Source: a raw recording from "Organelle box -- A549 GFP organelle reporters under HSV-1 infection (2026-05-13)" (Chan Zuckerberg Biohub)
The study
Live A549 human lung adenocarcinoma cells, each well carrying one of eight GFP-tagged organelle markers, are left uninfected or infected with mCherry-tagged herpes simplex virus 1 (HSV-1) at MOI 3 and filmed on a spinning-disk confocal.

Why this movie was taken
It is one of 16 infected fields with this marker, alongside 9 uninfected fields in well D5, collected to follow an organelle, cell shape, virus signal and nuclei together. Nobody chose it for what it shows. Four panels of one field: top left, GFP-RAB11A (recycling endosomes), the archive's maximum projection, which may not span the full cell depth; top right, label-free phase reconstructed from brightfield, one plane; bottom left, viral mCherry, which fills infected cells, one plane; bottom right, Hoechst (DNA), one plane. 0.352 µm per pixel. Eight frames, 0 to 21 h after virus was added, every 3 h, so cells can move, divide or detach unseen between frames. Contrast is fixed, with gamma 0.7 for fluorescence; the brightest parts can saturate. Bleaching, drift and focus are uncorrected. Fields of one well may overlap and are not independent replicates.

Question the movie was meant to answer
Over 21 h after HSV-1 is added, do the RAB11A signal, cell shape, viral mCherry and nuclear DNA stain change, and if so when and in which cells?

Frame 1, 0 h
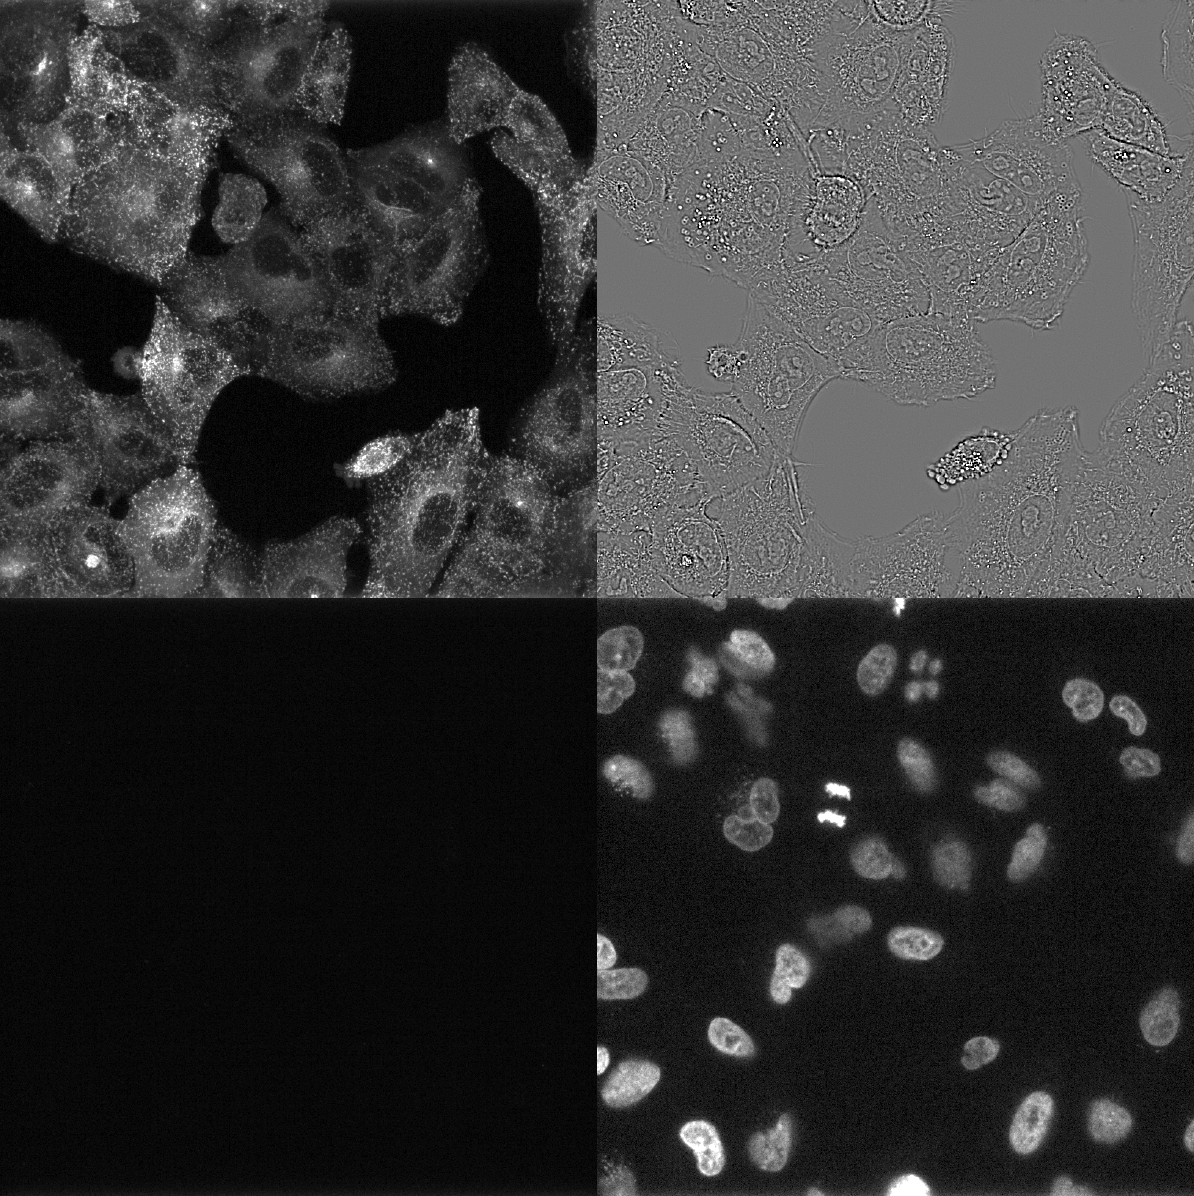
These A549 lung epithelial cells run a recycling pathway marked by GFP-RAB11A, a GTPase that helps carry endocytosed receptors and membrane from endosomes back to the surface, often by way of a hub near the centrosome. HSV-1 delivers its genome to the nucleus, replicates there, and acquires its final envelope from cytoplasmic membranes. Other work implicates endocytic membrane and RAB11 in that envelopment, so the experiment asks whether infection reorganises this compartment alongside the nucleus and cell shape.

At 0 h the cells show no detectable viral expression: mCherry is at background everywhere, which does not exclude virions already bound or entering. Most cells lie flat in cohesive islands with open substrate between them. RAB11A marks scattered puncta throughout their cytoplasm, and several cells also concentrate it beside the nucleus, probably at the recycling hub. Its level varies from cell to cell, likely through unequal expression. Most nuclei are smooth ovals with darker nucleoli. The population is still cycling, as one rounded cell in the upper island is in anaphase, its chromatin split into two compact plates. Some abnormality predates any viral effect: one cell has a nucleus in several small pieces, and a contracted, blebbed, RAB11A-bright cell at an island edge is probably stressed or dying.

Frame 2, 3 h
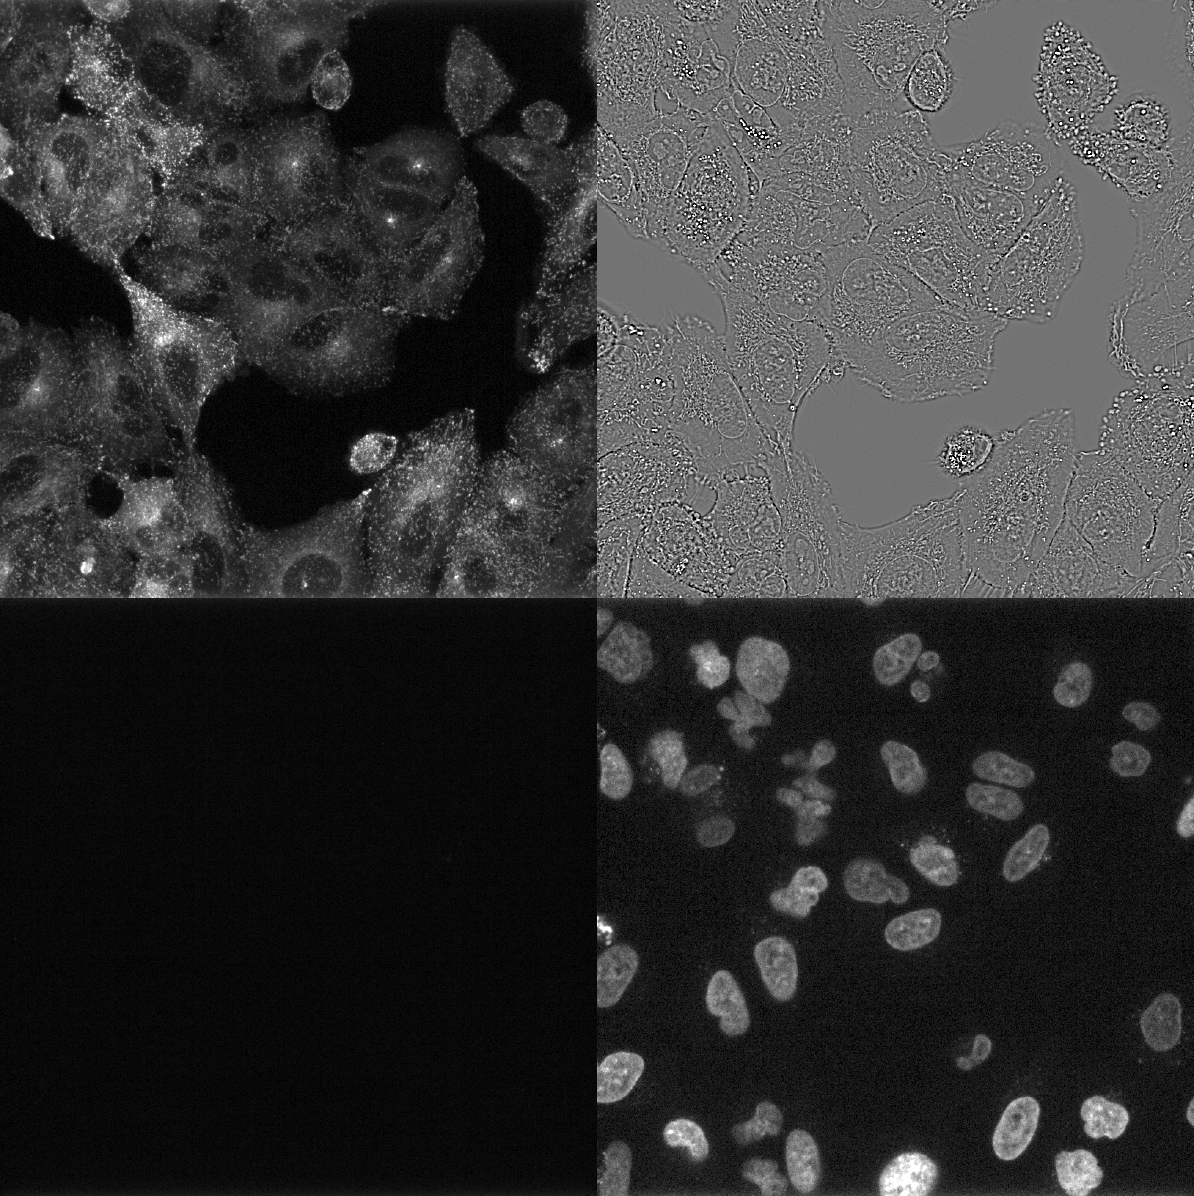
The cells are still in the stage before detectable viral expression. mCherry remains at background, but early viral genes in other HSV-1 work can be active by now, and the reporter must also accumulate and mature, so silence does not mean uninfected.

The RAB11A network keeps its basic layout of scattered puncta. Several cells show compact juxtanuclear spots, including one beside each of two neighbouring nuclei in the central island, which fits recycling membrane gathered near centrosomes. With no viral signal, this is probably ordinary variation.

The anaphase cell has left mitosis: its condensed plates are gone and flat cells occupy the site. Irregular, lobed nuclei there may be its daughters, though three unseen hours prevent certain assignment.

Some cells at free edges contract. The cell with the fragmented nucleus has rounded, and the island at upper right now includes a compact cell. The already blebbed, RAB11A-bright cell stays contracted with a smaller nuclear remnant, consistent with continuing death. Viral entry could contribute, but so could pre-existing stress or normal motility.

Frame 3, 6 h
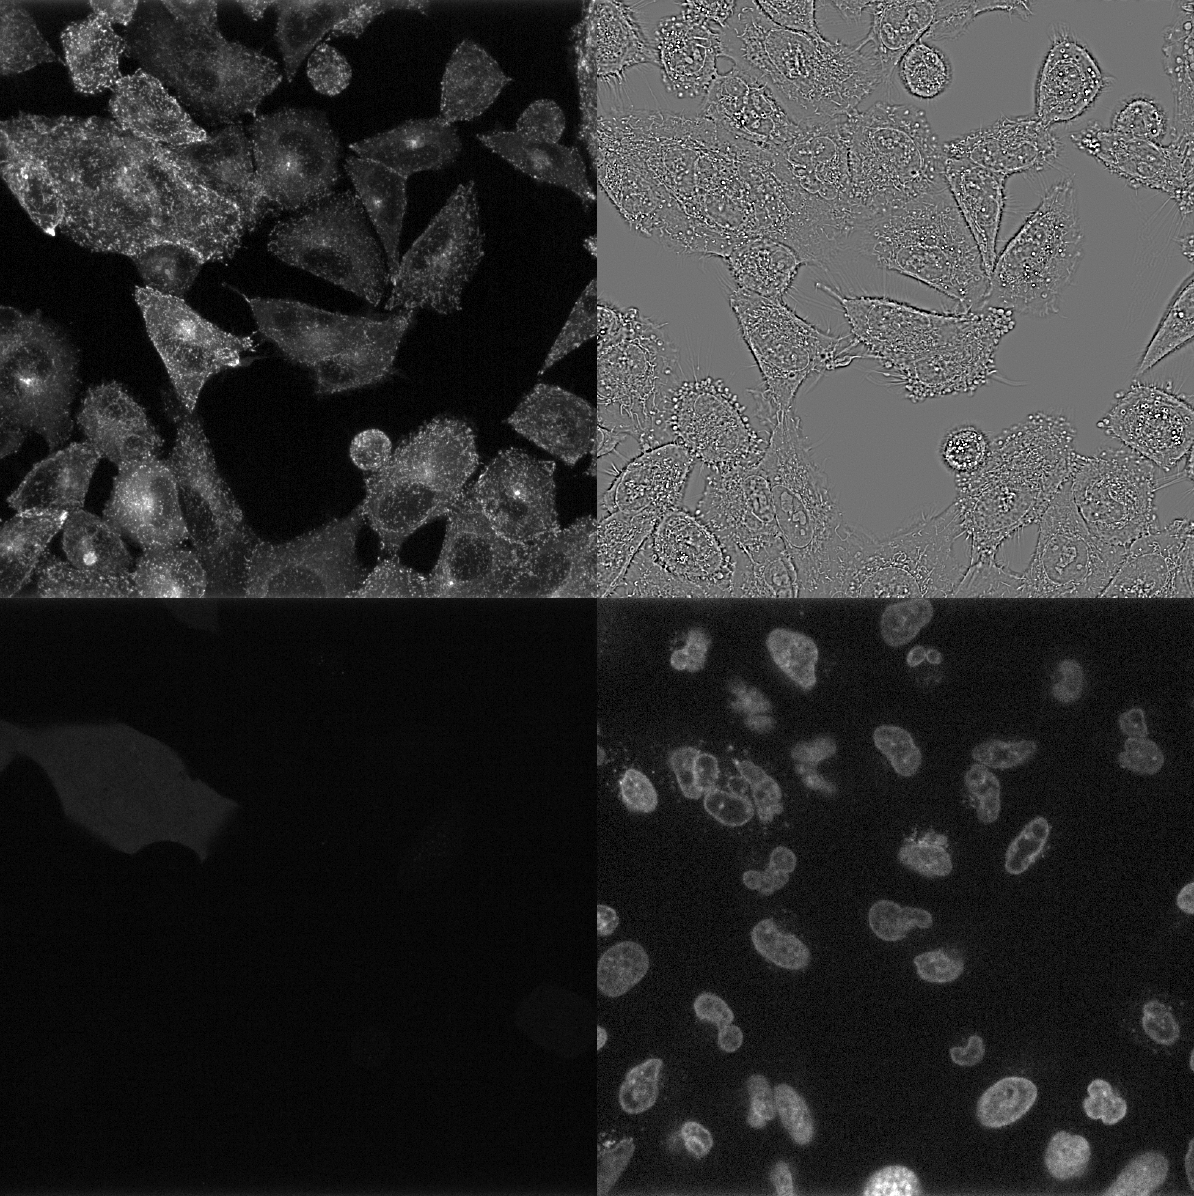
Infection has now become detectable and is remodelling nuclei and cell contacts. Viral mCherry evenly fills one large RAB11A-positive body in the upper-left island, which contains a cluster of about four or five nuclei where separate cells lay at 3 h. This is most likely a syncytium made by viral glycoprotein-driven fusion, although overlapping cells are possible. A few other cells show only a trace of mCherry.

Nuclei in that body, and the elongated nucleus at the central island's free edge, now carry DNA stain in a rim around a darker interior. This fits viral replication compartments pushing host chromatin outward. The elongated nucleus belongs to a cell with barely detectable mCherry, so the reporter probably lags behind replication.

The central island has come apart, its cells contracting and trailing retraction fibres. Many are mCherry-dark, so they may be infected but unreported. RAB11A stays punctate, with juxtanuclear hubs persisting in several cells; the fused body scatters its puncta widely without one dominant hub.

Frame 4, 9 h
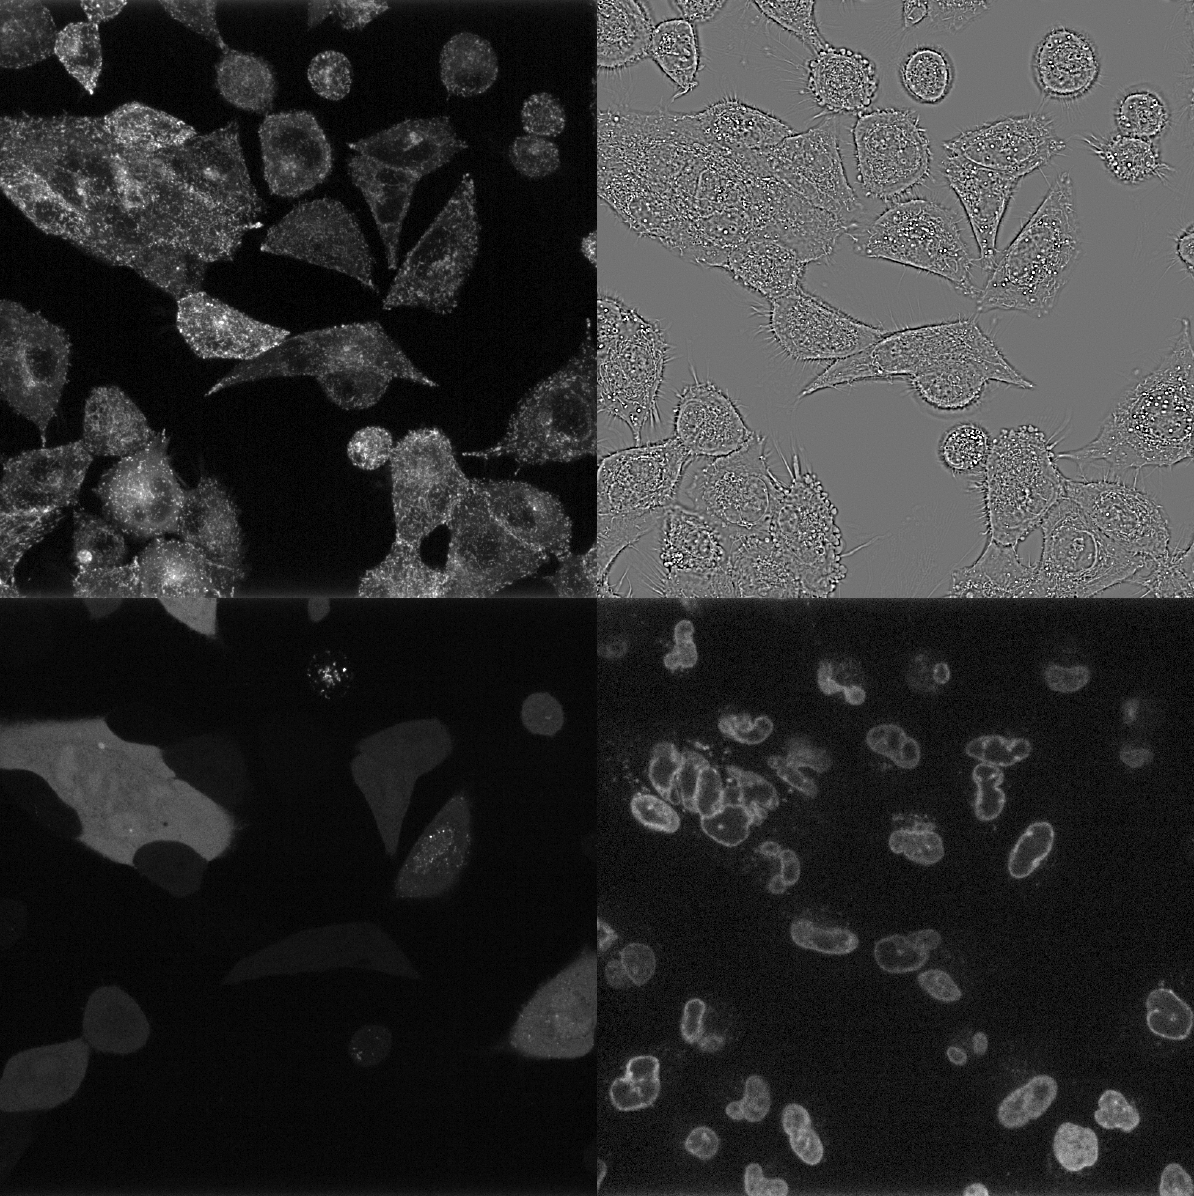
Viral expression has spread from one body and a few faint cells to many, and the recycling pathway is starting to lose its central hubs. mCherry has brightened more than fourfold in the fused body and now fills cells in several islands, at very different levels, as expected if infections start and progress unequally. The elongated cell whose nucleus was already rimmed at 6 h is now clearly positive, supporting replication before strong reporter signal. Its mCherry is granular and strongest over the nucleus, so the tagged product probably enters or is retained there. DNA rims have become common, including in mCherry-dim cells.

The fused body now shows a broader cluster of abutting nuclei, which supports the syncytium reading. Its neighbours remain much dimmer across sharp borders, so they have probably not joined its cytoplasm.

RAB11A has changed from a juxtanuclear spot to dispersed puncta or streaks in several cells, although hubs persist in the lower-left island. Infection may be redirecting recycling membrane, but contraction could also rearrange it. Cells retract and round, some while mCherry-dark, opening more substrate. The rounded cell with the fragmented nucleus shows mainly coarse mCherry specks, in its interior and along its edge. They were barely visible at 6 h, so growing aggregates or viral material are likelier than unchanging autofluorescence.

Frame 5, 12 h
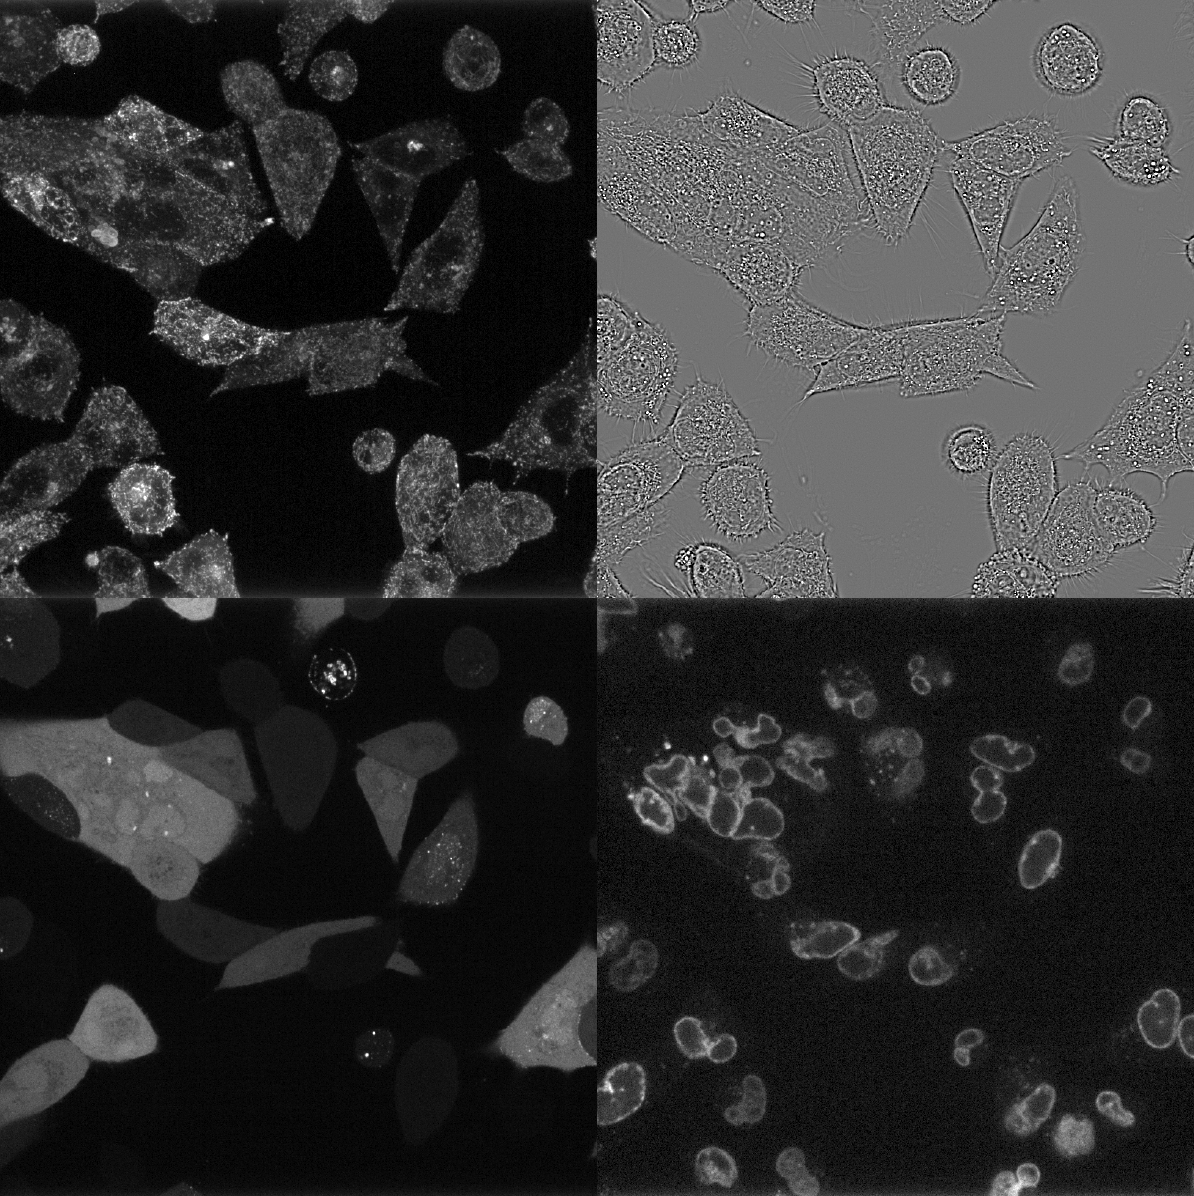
Viral expression is now widespread but staggered, and infected cells have probably begun a second fusion. Beside the syncytium's right end, a squarish cell and a wedge-shaped cell stood apart across open substrate at 9 h. One teardrop-shaped cell now occupies their place, holding two adjoining nuclei and evenly filled with dim mCherry. Fusion fits best, though three unseen hours leave overlap or loss of one cell possible.

The syncytium's right-hand and lower neighbours have brightened yet keep distinct mCherry borders, so they are more likely expressing virus themselves than sharing its cytoplasm. In the paired cells beyond the teardrop, the triangular one has outpaced its partner, so they too remain separate. Several syncytial nuclei stand out slightly brighter in mCherry, as the elongated cell's nucleus did at 9 h.

Many nuclei now have thin DNA rims around large dark interiors, consistent with expanding replication compartments. Both lower islands keep separating, including around mCherry-dark or dim cells.

Most RAB11A puncta stay dispersed in the syncytium, but coarse rounded bodies several micrometres across have appeared near its lower edge, possibly swollen or clustered endosomes. The upper cell of the pair has a brighter, compact juxtanuclear cluster despite its mCherry, so hub loss is not uniform. In the rounded cell with the fragmented nucleus the mCherry specks strengthen, as growing aggregates or acquired viral material would.

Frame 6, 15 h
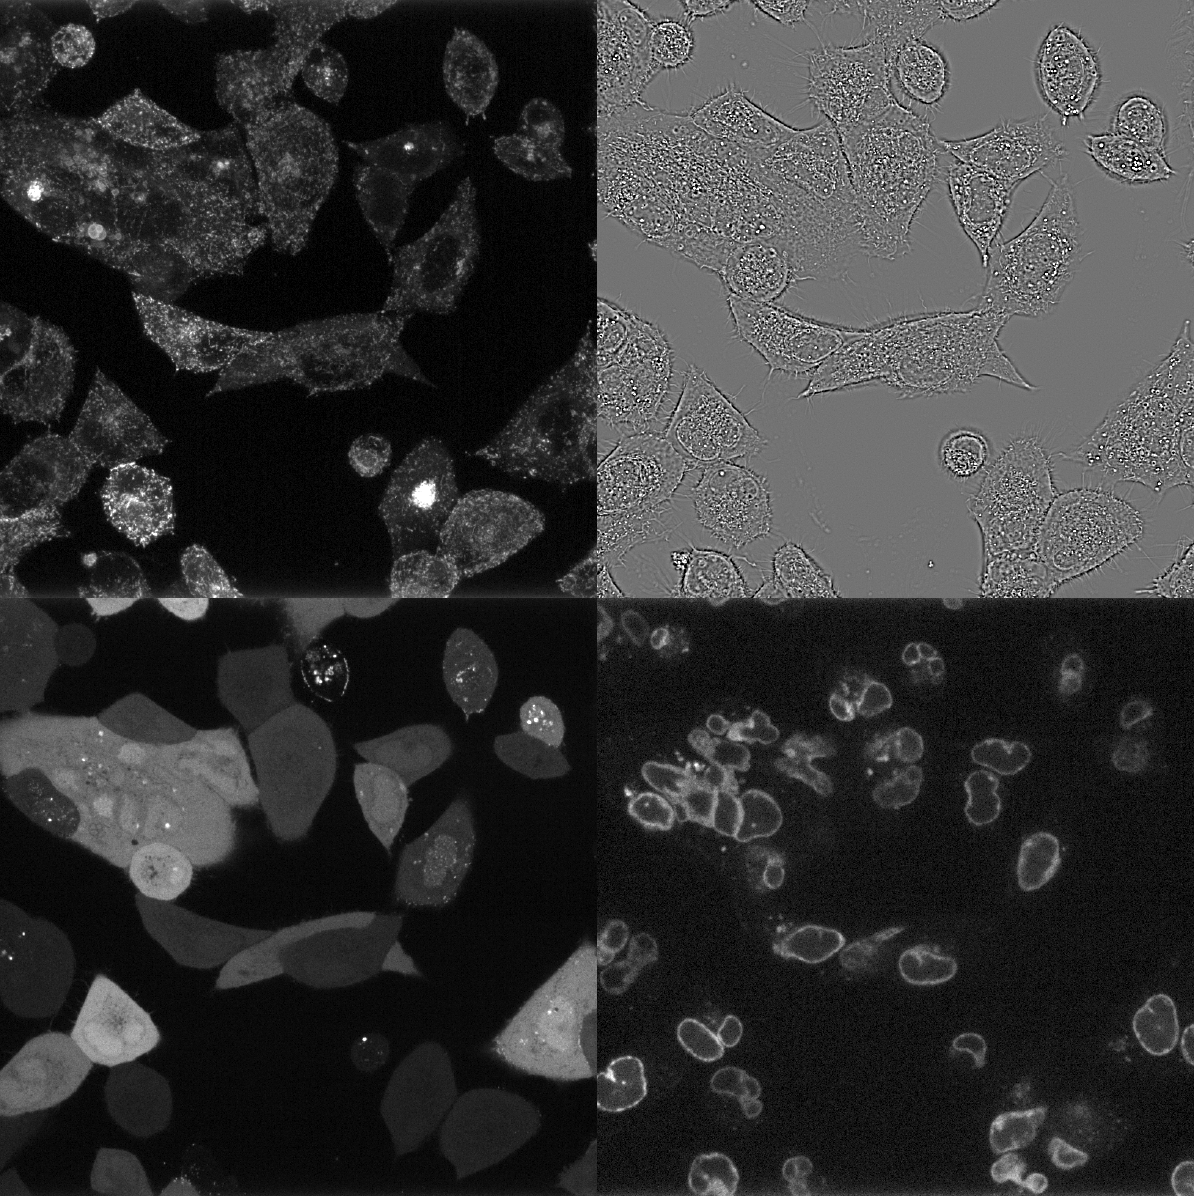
Infection is maturing, cells probably keep fusing, and RAB11A membrane takes different paths in different cells. Cells that were dark or barely positive, including several in the lower islands, now express mCherry. In the lower-right island, two adjoining mCherry-dark cells seen at 12 h have given way to one larger cell with even mCherry, probably by fusion, although overlap or loss of one cell is possible. Nuclear mCherry is now clear in the paired cells too, so nuclear entry or retention is common to many infected cells.

The syncytium's right-hand neighbour now nearly matches its mCherry, but a thin darker seam still divides them. Shared cytoplasm should leave no seam, so converging expression in separate cells is likelier than fusion. The upper and left neighbours stay dim and sharply bounded; the lower one rounds and outshines the syncytium, so these probably remain separate too.

RAB11A condenses into an intense juxtanuclear mass in one dim lower-right cell and a compact spot in the syncytium's left neighbour. A contracted lower-left cell that is only now turning mCherry-positive instead keeps a central concentration alongside bright peripheral puncta. Clustering could reflect redirected recycling or aggregation. Some contracted cells have spread again, so rounding is not one-way.

